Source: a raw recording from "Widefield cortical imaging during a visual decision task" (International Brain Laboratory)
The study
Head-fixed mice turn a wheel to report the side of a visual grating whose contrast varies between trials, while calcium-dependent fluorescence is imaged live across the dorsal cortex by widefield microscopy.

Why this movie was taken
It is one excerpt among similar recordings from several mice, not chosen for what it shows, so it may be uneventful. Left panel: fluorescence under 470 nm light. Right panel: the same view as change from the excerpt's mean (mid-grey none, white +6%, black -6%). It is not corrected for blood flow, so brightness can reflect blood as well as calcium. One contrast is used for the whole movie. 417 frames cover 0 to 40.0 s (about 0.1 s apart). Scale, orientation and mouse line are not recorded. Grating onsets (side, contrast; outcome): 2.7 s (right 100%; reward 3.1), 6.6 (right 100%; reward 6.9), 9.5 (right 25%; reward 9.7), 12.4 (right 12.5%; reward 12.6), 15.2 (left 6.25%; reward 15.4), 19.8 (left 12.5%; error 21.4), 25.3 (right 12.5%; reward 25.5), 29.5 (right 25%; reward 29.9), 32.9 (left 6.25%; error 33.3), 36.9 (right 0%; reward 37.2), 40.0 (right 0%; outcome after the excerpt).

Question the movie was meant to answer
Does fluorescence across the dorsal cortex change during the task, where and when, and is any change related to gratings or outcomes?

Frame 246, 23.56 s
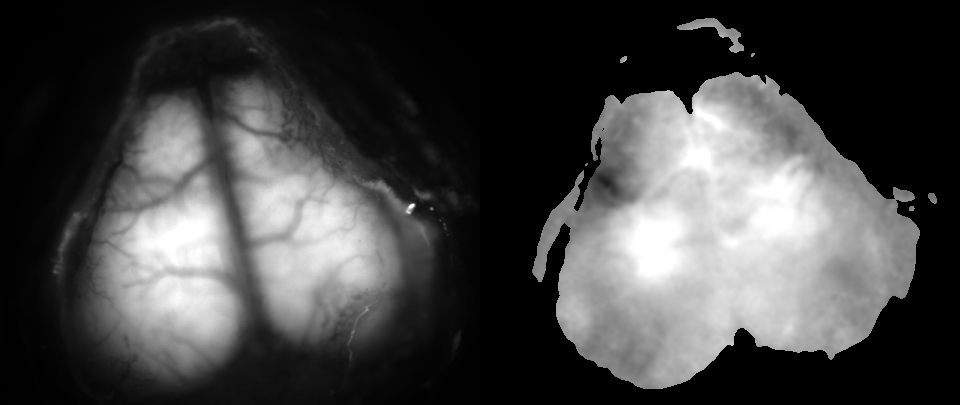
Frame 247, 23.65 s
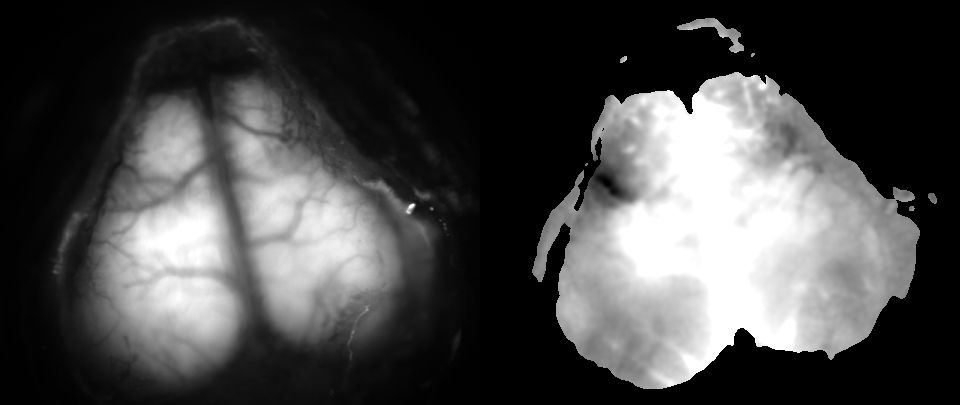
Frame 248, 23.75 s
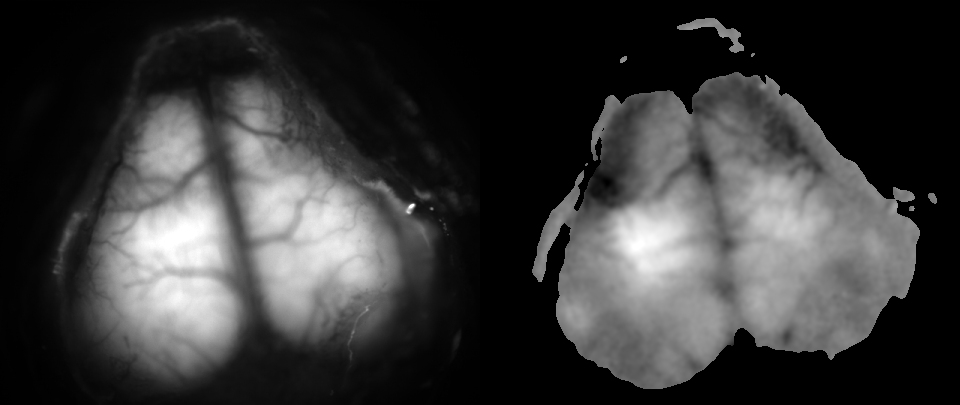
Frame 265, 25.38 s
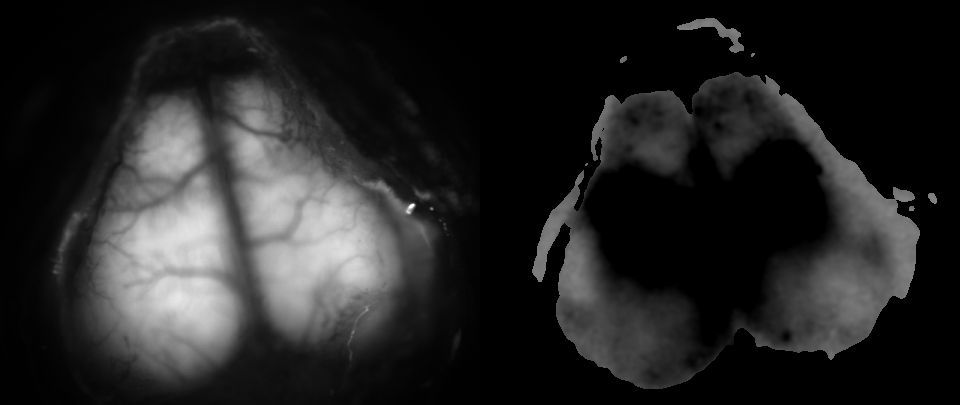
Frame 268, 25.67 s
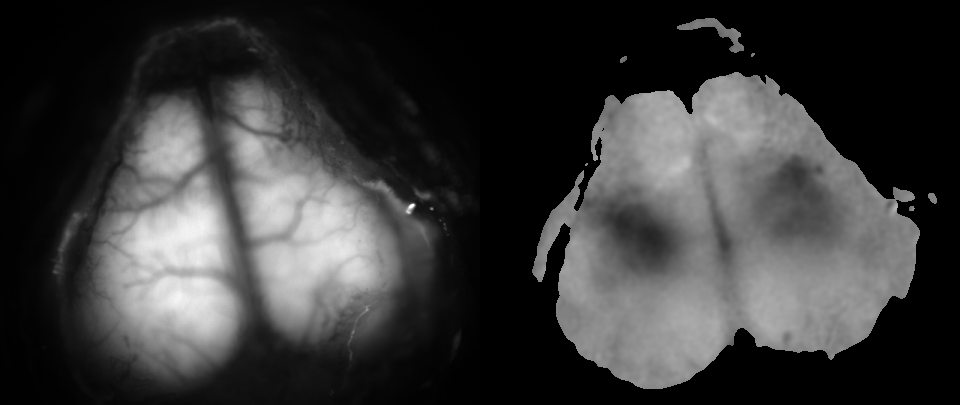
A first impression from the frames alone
Raised somatomotor state before both errors, lower state before most other weak-grating trials. Seen: the 19.8 and 32.9 s gratings meet somatomotor cortex at or above its mean, and both end in error. The other trials of 25% or less (9.5, 12.4, 15.2, 25.3, 29.5, 36.9 s) meet low, falling or only near-mean patches, and all are rewarded; the left 6.25% trial at 15.2 s is a useful match to the left 6.25% error at 32.9 s. The two other raised starts (2.7 and 6.6 s) had 100% gratings and were rewarded. Inference: ongoing movement or arousal before a faint stimulus may degrade its use, while a strong stimulus survives. Both errors were left gratings among mostly right ones, so a side bias could explain them.

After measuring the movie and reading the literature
Brighter cortex before two errors; cause untested
In one 40-second excerpt from one mouse, two cortical patches were brighter before both faint gratings it got wrong than before the seven it got right, but this did not repeat in excerpts from three other mice, and because both errors were on the less common side, a habit of answering "right" could equally explain them.

What cannot be tested comes first. The record holds no wheel trace, video, block identity, blood-flow correction or further trials, so the cause of these two errors is untested, and the observation concerns two errors in one excerpt of one mouse.

Within that limit it is real. In the half second before a faint grating, two bilateral patches, probably somatomotor cortex (no atlas alignment), stood at +2.3% and +3.7% before both errors and at -2.0% to -11.2% before all seven rewarded faint trials. Permutation gives p = 0.028. The ranking survives detrending, high-pass filtering, removal of the whole-cortex mean and nine placements of the discs. Motion, clipping and duplicated frames do not explain it, and subtracting the excerpt mean cannot change the ranking.

Several measurements soften it. Including the two bright, rewarded 100% trials gives p = 0.13. Before the 19.8 s error the patches were falling fast and were just below the mean at onset. The separation is gone between 2 and 1 s before the grating. The whole cortex and the midline vessel also lean the same way, and blood is uncorrected.

It does not repeat in the three other movies: AUC 0.50, 0.40 and 0.71, pooled p = 0.45. An effect as large as FD_28's would have been detected there; one half as large would have been missed about a third of the time. Against this, the one error in FD_36 ranks highest once the cortical mean is removed, and pooling all four movies on raw level gives one-sided p of about 0.05, two-sided 0.09, because FD_28 is included. Matching side as well as movie gives p = 0.22 on 11 trials.

Side is the main confound. Both FD_28 errors were left gratings in a mostly right excerpt: 2 errors of 3 left, 0 of 6 right, p = 0.08. Across FD_28, FD_14 and FD_36, rarer-side faint gratings gave 4 errors of 6 and commoner-side 0 of 20. This count is post hoc, and FD_21 contradicts it: 4 of its 5 errors were on the commoner side. Mice in this task are known to use the side prior. I put side bias with a coinciding state at about 60%, chance unrelated to side at 20% and a movement or arousal effect at 15%.

The nearest study opened, Jacobs et al., found in a very similar task that pre-grating state, strongest in somatomotor cortex, tracked engagement but barely differed between correct and incorrect choices. What remains new, mean level against wrong-direction choices at weak contrast, needs full sessions matched for side, block and movement.

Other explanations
1. Movement or arousal degrades use of a faint grating in this mouse (about 15%). For: 2 of 2 above 7 of 7, robust to filtering and placement; the all-four-movie raw pooled test is one-sided p = 0.04-0.05, two-sided 0.09. Against: that pooled result comes from FD_28 (three others p = 0.45); stratified by movie and side p = 0.22, only 11 informative trials; Jacobs et al. found little difference between correct and incorrect choices. Published IBL methods require a still wheel for 400-700 ms, so wheel turning should not fill the window; other movement could.
2. Chance unrelated to side (about 20%): two errors, region and contrast cut chosen after seeing the movie. Against: circular shift p of 0.02 or less.
3. Other, including engagement (about 5%): 19.8 s took 1.6 s to feedback, but so did rewarded 40.0 s (1.5 s), and error 32.9 s took 0.4 s.
A separate question is the source of the brightness. Blood flow may contribute: light is uncorrected and the midline vessel differs. The bilateral patch shape and survival after mean subtraction favour a local signal, but neither proves calcium.

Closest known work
Nearest: PMC7758730 (Jacobs et al. 2020; opened in passages). Same: head-fixed mice, wheel, gratings, widefield calcium, quiet period before the grating, strongest state effects in somatomotor cortex. It reports slightly lower mean baseline fluorescence before choice than miss trials, and state comparable before correct and incorrect choices (p = 0.057; p = 0.8). Differs: mainly 3-6 Hz power, not mean level. What is left as new: mean level versus wrong-direction choice at weak contrast, which these excerpts cannot establish.
PMC10241512 (opened): higher, desynchronized baseline activity goes with better auditory accuracy, only after errors; opposite sign, other area.
PMC11016285 (opened): inverted-U of pupil and movement with optimal performance; minutes-long states, no widefield.
PMC12408363 (opened): the prior in this task.
PMC8324299 (opened): similar task; subtracts the pre-stimulus baseline from stimulus-aligned averages.

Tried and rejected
Clipping, image motion, duplicated frames: not the cause. Slow drift: linear detrend and 5 s high-pass leave AUC 1.0. Excerpting: measuring change from the excerpt's mean cannot alter trial rank, but what counts as 'above mean' depends on this 40 s, and the excerpt limits the sample to two errors. Projection through uncorrected light could add blood signal; not testable here.
Disc placement: FD_28 9 of 9 positions AUC 1.0; FD_14 0.38-0.62; FD_21 0.3-0.5; FD_36 0.57-0.86. Discs in other movies were placed by eye on variance maps.
Other regions in FD_28: visual and frontal AUC 0.71-0.79.
Mean-subtracted test over four movies depends on units: p = 0.028 in percent, 0.092 in SD. Detrended or high-passed four-movie p = 0.077 and 0.065.
My first draft said only that power was low; the injection test corrects that. A check failed on a formatting error and was rerun as a check.

